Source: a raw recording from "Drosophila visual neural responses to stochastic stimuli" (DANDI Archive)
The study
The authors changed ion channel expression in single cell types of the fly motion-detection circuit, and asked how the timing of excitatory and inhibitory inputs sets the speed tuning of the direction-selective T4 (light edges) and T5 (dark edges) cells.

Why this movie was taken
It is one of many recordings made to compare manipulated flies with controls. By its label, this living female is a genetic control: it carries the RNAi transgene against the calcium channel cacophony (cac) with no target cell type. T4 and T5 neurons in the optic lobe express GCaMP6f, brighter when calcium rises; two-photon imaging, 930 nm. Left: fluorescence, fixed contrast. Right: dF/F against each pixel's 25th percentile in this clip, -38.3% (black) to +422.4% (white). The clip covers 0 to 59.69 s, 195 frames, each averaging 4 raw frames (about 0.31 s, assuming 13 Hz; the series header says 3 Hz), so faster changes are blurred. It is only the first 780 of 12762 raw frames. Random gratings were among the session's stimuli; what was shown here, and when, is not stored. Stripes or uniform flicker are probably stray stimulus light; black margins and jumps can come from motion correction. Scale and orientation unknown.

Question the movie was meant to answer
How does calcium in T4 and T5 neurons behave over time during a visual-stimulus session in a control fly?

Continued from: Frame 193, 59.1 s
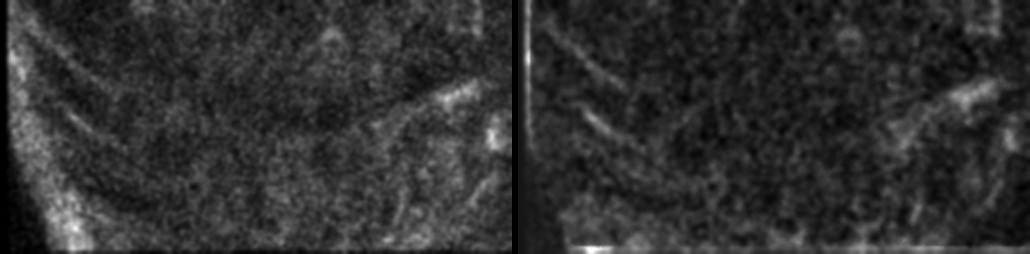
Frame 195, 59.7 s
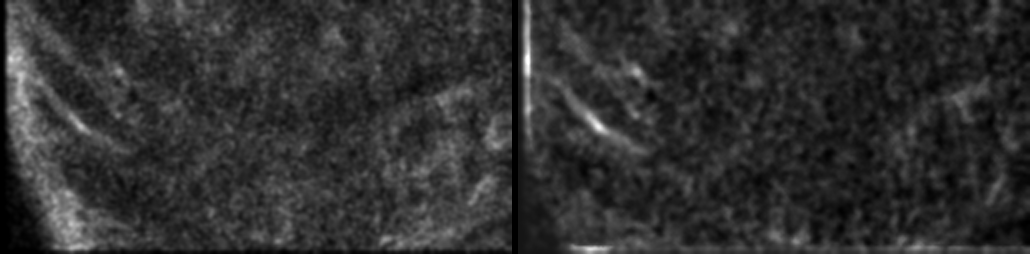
The fifth bout shifts its balance as the far T4/T5 strip loses calcium while processes beside the band gain it. The strip and its lobed end weaken by 59.4 s and are only faintly raised at 59.7 s, and the compact site at the far field edge also dims, so their drive has probably ended. Meanwhile the slender neurite nearest the band strengthens almost in place and at 59.7 s can be followed nearly back to the band. This supports band and neurites being parts of the same cells, with calcium building in an axon-like process.

Its companion grows fainter and more diffuse, and two compact spots, possibly varicosities or terminals, emerge near its tip at 59.7 s. Such opposite changes fit neighbouring cells driven at different moments, but a depth shift could sharpen one neurite while blurring the other. With no activity linking the two regions, this is not clearly a wave. The clip ends with the bout unfinished.

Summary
T4 and T5 neurons compute motion direction from excitatory and inhibitory inputs with different delays. In other work, preferred motion depolarises them and calcium enters their terminals. Here, they rested near baseline until about 8.3 s, then showed five bouts of calcium separated by quiet. In the first, scattered groups rose from 8.9 s, then a wave crossed the array away from the curved band (11.4–14.8 s), most sites staying raised for under a second. The second bout began at 21.8 s, and its wave retraced that path in the same direction (23.4–26.5 s). The third (33.2–35.7 s) and fourth (45.5–47.7 s) waves ran toward the band along a parallel strip, probably a neighbouring lobula plate layer with the opposite preferred direction. The band carried its own wave in bouts one and three, in opposite orders, and brightened in five, but stayed almost quiet in two and four. The fifth bout, from 57.5 s, repeated the opening of the first and was unfinished. The waves probably reflect edges crossing successive receptive fields, with calcium cleared after each.

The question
The movie answers this partly. In this control fly, T4/T5 calcium is low for seconds, then rises in bouts, handed between neighbouring sites about every 0.3–0.6 s. Rest at 7.7 s, the strong wave at 13.5 s, the arc at 34.2 s, weak local activity at 44.0 s and the unfinished bout at 59.7 s show this range; ordered travel is clear at 11.4–14.8, 23.4–26.5, 33.2–35.7 and 45.5–47.7 s. Two strips recruited by opposite travel fit direction-sorted terminals, but the stimulus is not recorded, so neither direction selectivity nor speed tuning is measured. T4 versus T5 identity can only be inferred. One control says nothing about cacophony, and frame averaging hides input timing.

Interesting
1. The bouts follow a stimulus schedule. They begin roughly every 11–13 s, the fifth repeats the first about 48.7 s later, and two other control flies and one fly with cacophony RNAi in CT1 show bouts at nearly the same times; in a fourth, drifting recording this could not be seen. A rhythm of one fly's state is therefore unlikely. Confidence is high that the schedule is shared; a cycle of four moving edges is a guess. Test: align all 12762 raw frames with the stimulus log.

2. The band joins bouts one, three and five but hardly two and four, and the two other controls measured show the same alternation. Background fluorescence also steps up in one, three and five and down in two and four, by nearly the same amount in dim and bright tissue, as stray screen light would. Light edges driving T4, whose dendrites lie in the innermost medulla layer (PMC6361130), and dark edges driving T5, whose dendrites would lie outside the field, would explain both. Confidence is moderate. Test: image separate T4 and T5 driver lines with single light and dark edges.

3. After the third wave, a far group on the first waves' strip stayed active and faded over about four seconds (36.9–41 s), whereas most wave sites cleared within a second. Repeated drive, slow network input or depth drift could explain it; confidence is low. Test: present one edge while imaging several depths with a calcium-insensitive red marker.

